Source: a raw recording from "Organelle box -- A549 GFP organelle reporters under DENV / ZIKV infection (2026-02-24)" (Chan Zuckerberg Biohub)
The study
Live A549 human lung adenocarcinoma cells, each well carrying one GFP-tagged organelle marker, are imaged in 3D every 6 h on a spinning-disk confocal, in two uninfected wells, one dengue-virus well and one Zika-virus well.

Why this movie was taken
It is one of nine fields with this marker from the Zika well (D3), part of a systematic collection and not chosen for what it shows; fields of one well may overlap and are not independent replicates. Left panel: GFP-tagged VPS35, a marker for retromer/endosomes, as a maximum projection that may not span the whole cell depth (gamma 0.7, fixed contrast, brightest parts can saturate). Right panel: label-free phase of the same field, one plane. No channel reports which cells are infected, and the dose is not given. There are 4 frames, at 0, 6, 12 and 18 h after the first; filming began a few hours after virus was added, exact delay not stated. Cells can move, divide or detach unseen between frames. 0.352 µm per pixel; no correction for bleaching, drift or focus.

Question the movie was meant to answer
In a well given Zika virus, do the VPS35 signal and the cells' number, shape and appearance in phase change over 18 h, and how does this compare with uninfected and dengue wells?

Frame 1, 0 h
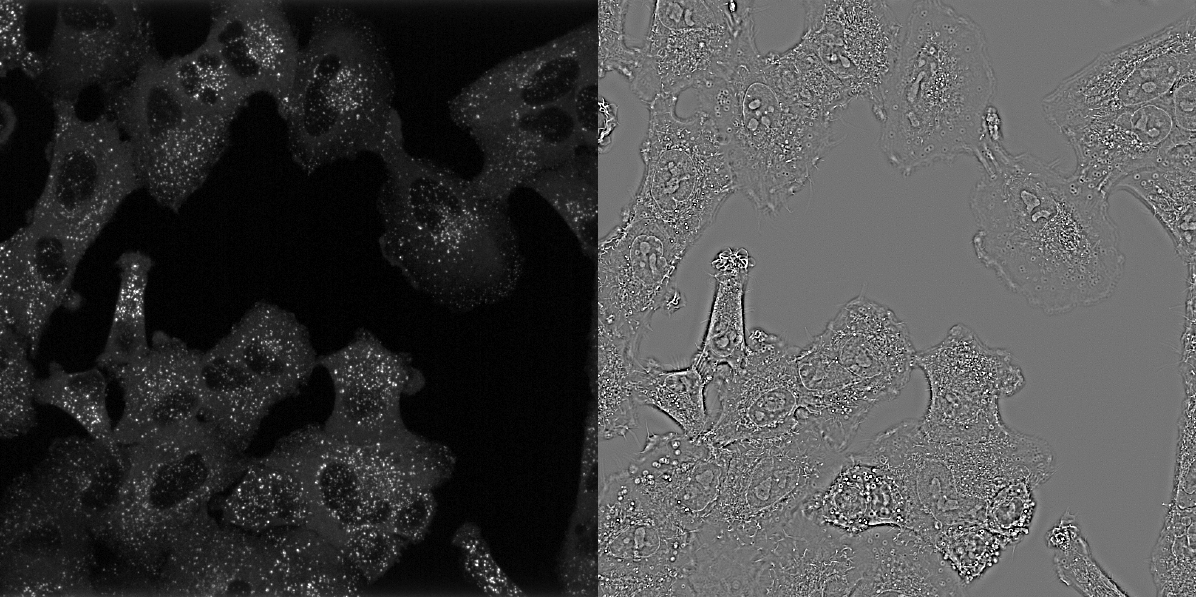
These A549 cells carry GFP on VPS35, the core of the retromer coat. From other work, VPS35 joins VPS26 and VPS29 in the cytosol and is recruited to endosomes by Rab7 and SNX3. There, retromer helps sort cargo away from lysosomes, back to the Golgi or the plasma membrane. Zika virus enters through acidifying endosomes, then replicates on ER membranes. The time course therefore asks whether infection, or the cell stress it causes, alters this endosomal pool and the cells' survival.

At 0 h, retromer is in its expected two pools: discrete puncta, consistent with coated endosomes, over a dim cytosolic haze that is largely excluded from nuclei. The few spots over nuclei probably lie above or below them in the projection. Endosomes crowd beside the nucleus in some cells and scatter in others, so the cells already vary before any change is followed.

Most cells are flat and well spread, with clear nuclei and nucleoli and thin lamellar margins along the cell-free gaps. A few are narrow or contracted and granular in phase. The narrow ones have brighter VPS35 signal, perhaps because they are thicker. These cells may be stressed, retracting or naturally variable; nothing here identifies them as infected.

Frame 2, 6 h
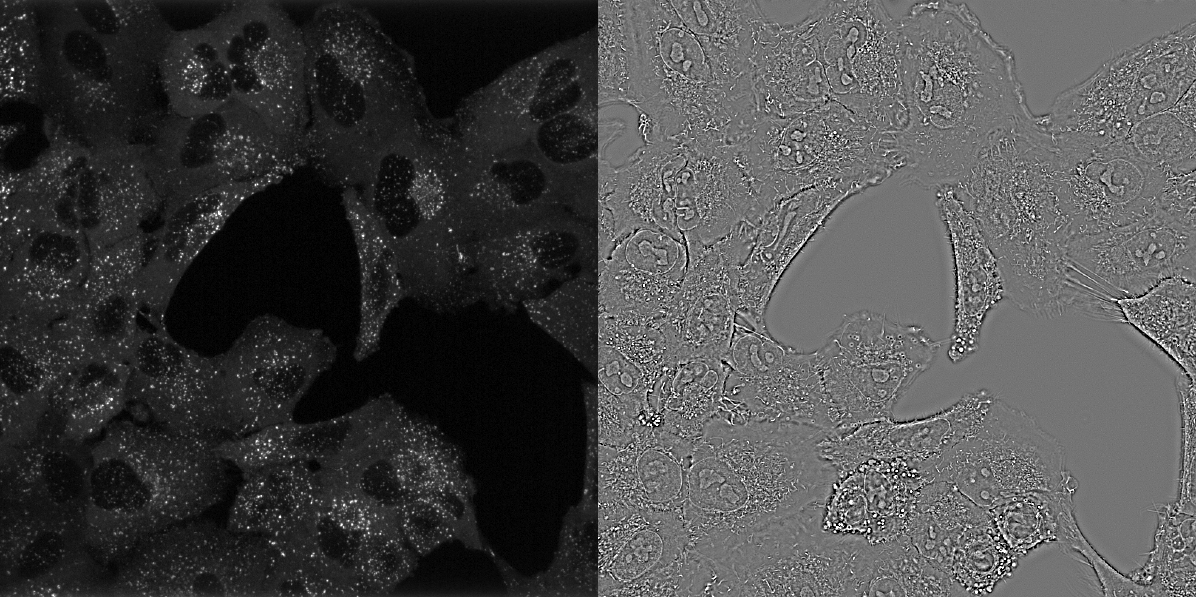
The cells have spread and moved into much of the open space, so the population is still motile and adherent 6 h on. Cell-free area falls from about 37% to 22% of the field; the large gap shrinks from roughly 12,300 to 7,600 µm² and is pinched by a tapered cell, but remains one connected space. More nuclei lie in the field. Migration from outside, division or both could supply them; no mitosis is caught, although one cell to the left now shows a deeply cleft nucleus or two nuclei pressed together, perhaps recent daughters. Smooth, inward-curved borders, with cells stretched along them, suggest actomyosin tension between adhesions, while other margins remain flat and lamellar.

Retromer keeps its punctate endosomal pool and cytosolic haze, with no field-wide loss or clumping. The brighter puncta are about 9% dimmer, but the haze is unchanged and the puncta are as sharp as before, so bleaching or defocus is an unlikely cause. A different mix of cells, smaller endosomes or slightly less coat remain possible. Narrow cells along the gap are again brighter in haze as well as puncta, supporting the thickness explanation. Beside the gap, one bean-shaped nucleus curves around a compact cluster of endosomes.

The narrow cell that projected into the gap can no longer be identified; it may have spread, moved or detached. Granular cells persist in the lower cluster, still attached and VPS35-positive, so their appearance has not meant rapid death.

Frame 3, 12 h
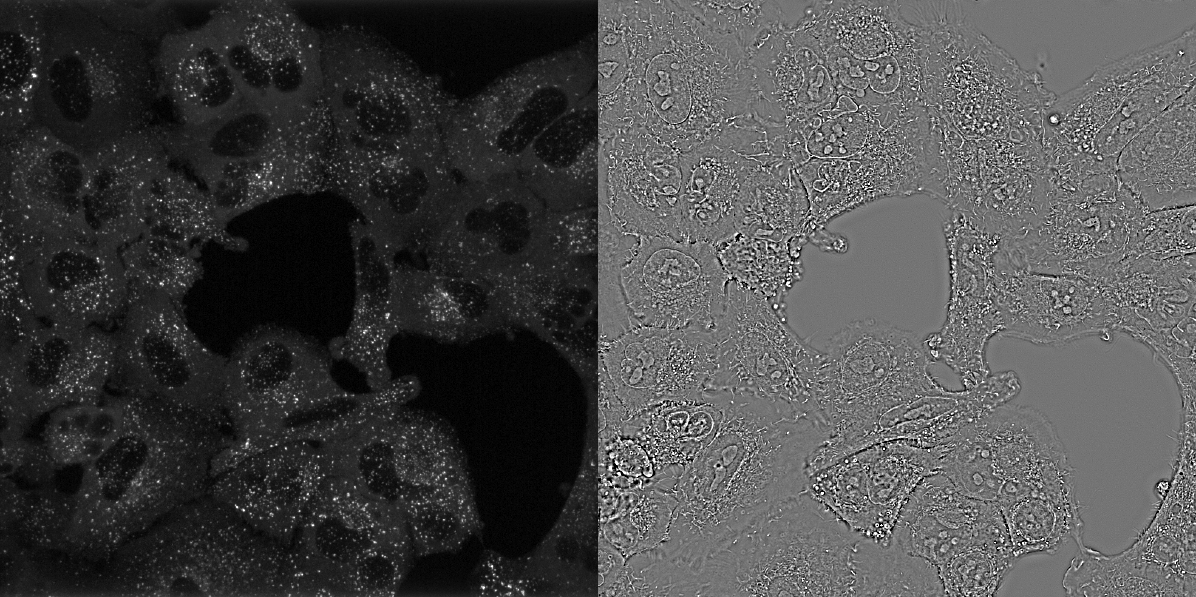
The cells are still migrating and remodelling their contacts rather than detaching en masse. The tapered cell between the openings has broadened and now meets cells below, turning the connected space into separate gaps of roughly 2,400 and 3,400 µm². The cell beneath the central gap has spread a thin, VPS35-poor lamella, probably actin-driven, with its endosomes kept nearer the nucleus. The gap's left border has been reorganised: the long cell lining it is no longer recognisable, and a compact, granular cell sits there near a blunt protrusion. It may be retracting or passing through; infection cannot be inferred.

Nuclear shape is now changing in several cells. Some nuclear shadows are two- or three-lobed, including one beside the right-hand gap, and one cell at the lower left holds a cluster of small round shadows. Perinuclear membrane compartments pressing on nuclei, faulty division or vacuoles could each produce this; a few such cells were present earlier.

The strongly granular look of the lower cluster has softened, suggesting flattening or recovery, although cells could have exchanged places unseen. Another rounded, granular cell now lies at the lower left.

Retromer remains on discrete puncta, scattered in most cells and crowded beside the nucleus in a few, as before. Endosomal recruitment therefore persists at 12 h, without a clear field-wide redistribution.

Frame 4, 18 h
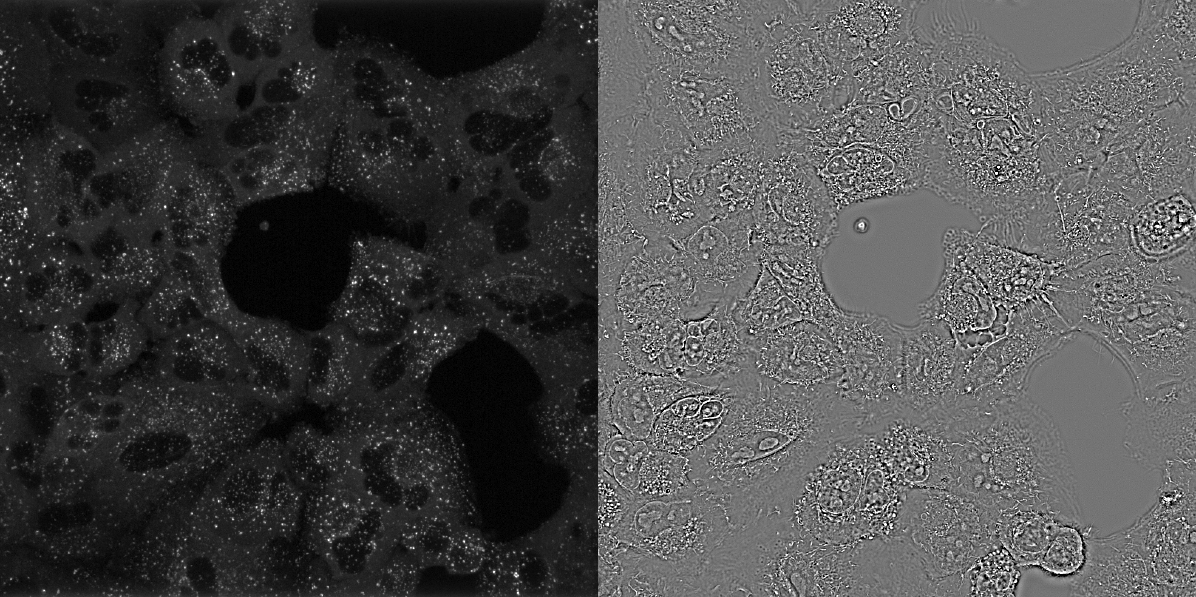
The cells continue closing the sheet. Several nuclei now occupy the broadened bridge between the gaps, where a tapered cell and a long, thin cell lay at 12 h; the central gap is rounder and about a fifth smaller, and the right-hand gap has lost about two fifths of its area. Spreading and migration probably did this, with division a possible contributor. On the bridge, a compact granular cell or pair has fine strands reaching its neighbours, probably retraction fibres left as it contracted.

Strong granularity is back in the lower cluster. A smooth rounded pair and a rounded granular cell now stand where granular cells sat at the cluster's edge earlier, and another rounded granular cell has appeared at the right margin. The pair keeps VPS35 puncta and a nuclear outline in at least one cell. They could be daughters after division or cells losing adhesion; no chromosomes or dying cells are resolved.

Lobed or clustered nuclear shadows, already present in several cells, are now seen in about half, some curving around a punctate zone. In other work, Zika bends nuclei into a bean shape beside its membrane viroplasm (PMC8699624), but irregular or multiple nuclei, or vacuoles, could look similar.

VPS35 remains punctate, so retromer still associates with endosomes at 18 h. This field shows no mass cell loss or retromer collapse; nothing in it shows which cells are infected.

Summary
VPS35 cycles between the cytosol and endosomes, where retromer sorts cargo away from lysosomes. Throughout the movie it kept both pools, as puncta over a dim haze, scattered in most cells and crowded beside the nucleus in some. The flat A549 cells moved and spread into the open space, which fell from about 37% of the field at 0 h to 22%, 17% and 11%. By 12 h bridging cells had split it into separate gaps, and by 18 h these were smaller. Migration and spreading, probably actin-driven, best explain this; division or arrival from outside may have added cells, but neither was caught. The brighter puncta dimmed by about a fifth over 18 h while the haze and punctum sharpness held steady, so bleaching or focus is an unlikely cause. Strongly granular cells were present from 0 h. Lobed nuclear shadows rose from a few cells at first to several at 12 h and about half at 18 h, when rounded cells also stood out.

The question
Partly. Nuclei in the field increase and gaps close, with no mass loss, although individual deaths and replacements could be missed. Three uninfected fields, from two wells, and one dengue field filled in similarly (to 8–13% and 5% open), as did a second Zika field. Survival does not argue against infection: in one A549 study, cell rounding lowered electrical impedance only from about 24 h after Zika (PMC9431523). VPS35 stays punctate in every field. The dimming here is not specific to Zika, because one uninfected field dimmed as much (24%) and the second Zika field barely did (4%). In phase, fine texture rose slightly in the Zika and dengue fields and fell in the uninfected ones, but focal plane and cell flattening could contribute; granular or rounded cells also occur without virus. Nuclear shape differs most: by eye at 18 h, with field names hidden, about 40–50% of nuclear shadows were strongly lobed, crescent or clustered in the two Zika fields and the dengue field, against 11–14% in the uninfected ones. An automated outline measure did not separate the wells reliably, few fields were compared and infected cells are unmarked, so this is suggestive of a virus effect, not proof.

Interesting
1. Lobed or clustered nuclear shadows become more common from 12 h, some curving around punctate zones. Zika viroplasms bend nuclei into a bean shape (PMC8699624), and Zika replication vesicles gather on one side of the nucleus in about 80% of infected A549 cells by 24 h (PMC13288479). A cell near the top already had clustered shadows at 0 h, and uninfected fields contain some, so multinucleation or natural variation also contributes. Confidence in the increase is moderate, in a viral cause low to moderate. Test: DNA, lamin and viral envelope or dsRNA staining, with matched controls.

2. Granular cells survive for hours in the lower cluster, softening at 12 h, with prominent granularity there again at 18 h and rounded cells at the same edge. This could be reversible stress, vacuole or lipid-droplet build-up, or exchange of cells. Confidence is moderate for the granularity, low for its cause. Test: frequent imaging with lipid, lysosome and death dyes.

3. VPS35 puncta crowd beside some nuclei while neighbours scatter theirs, in uninfected cells too. This may reflect dynein-driven transport, cell-cycle stage or cell shape. Confidence is high in the variation, low in its cause. Test: measure punctum-to-nucleus distance in 3D with Golgi and microtubule markers, then inhibit dynein.

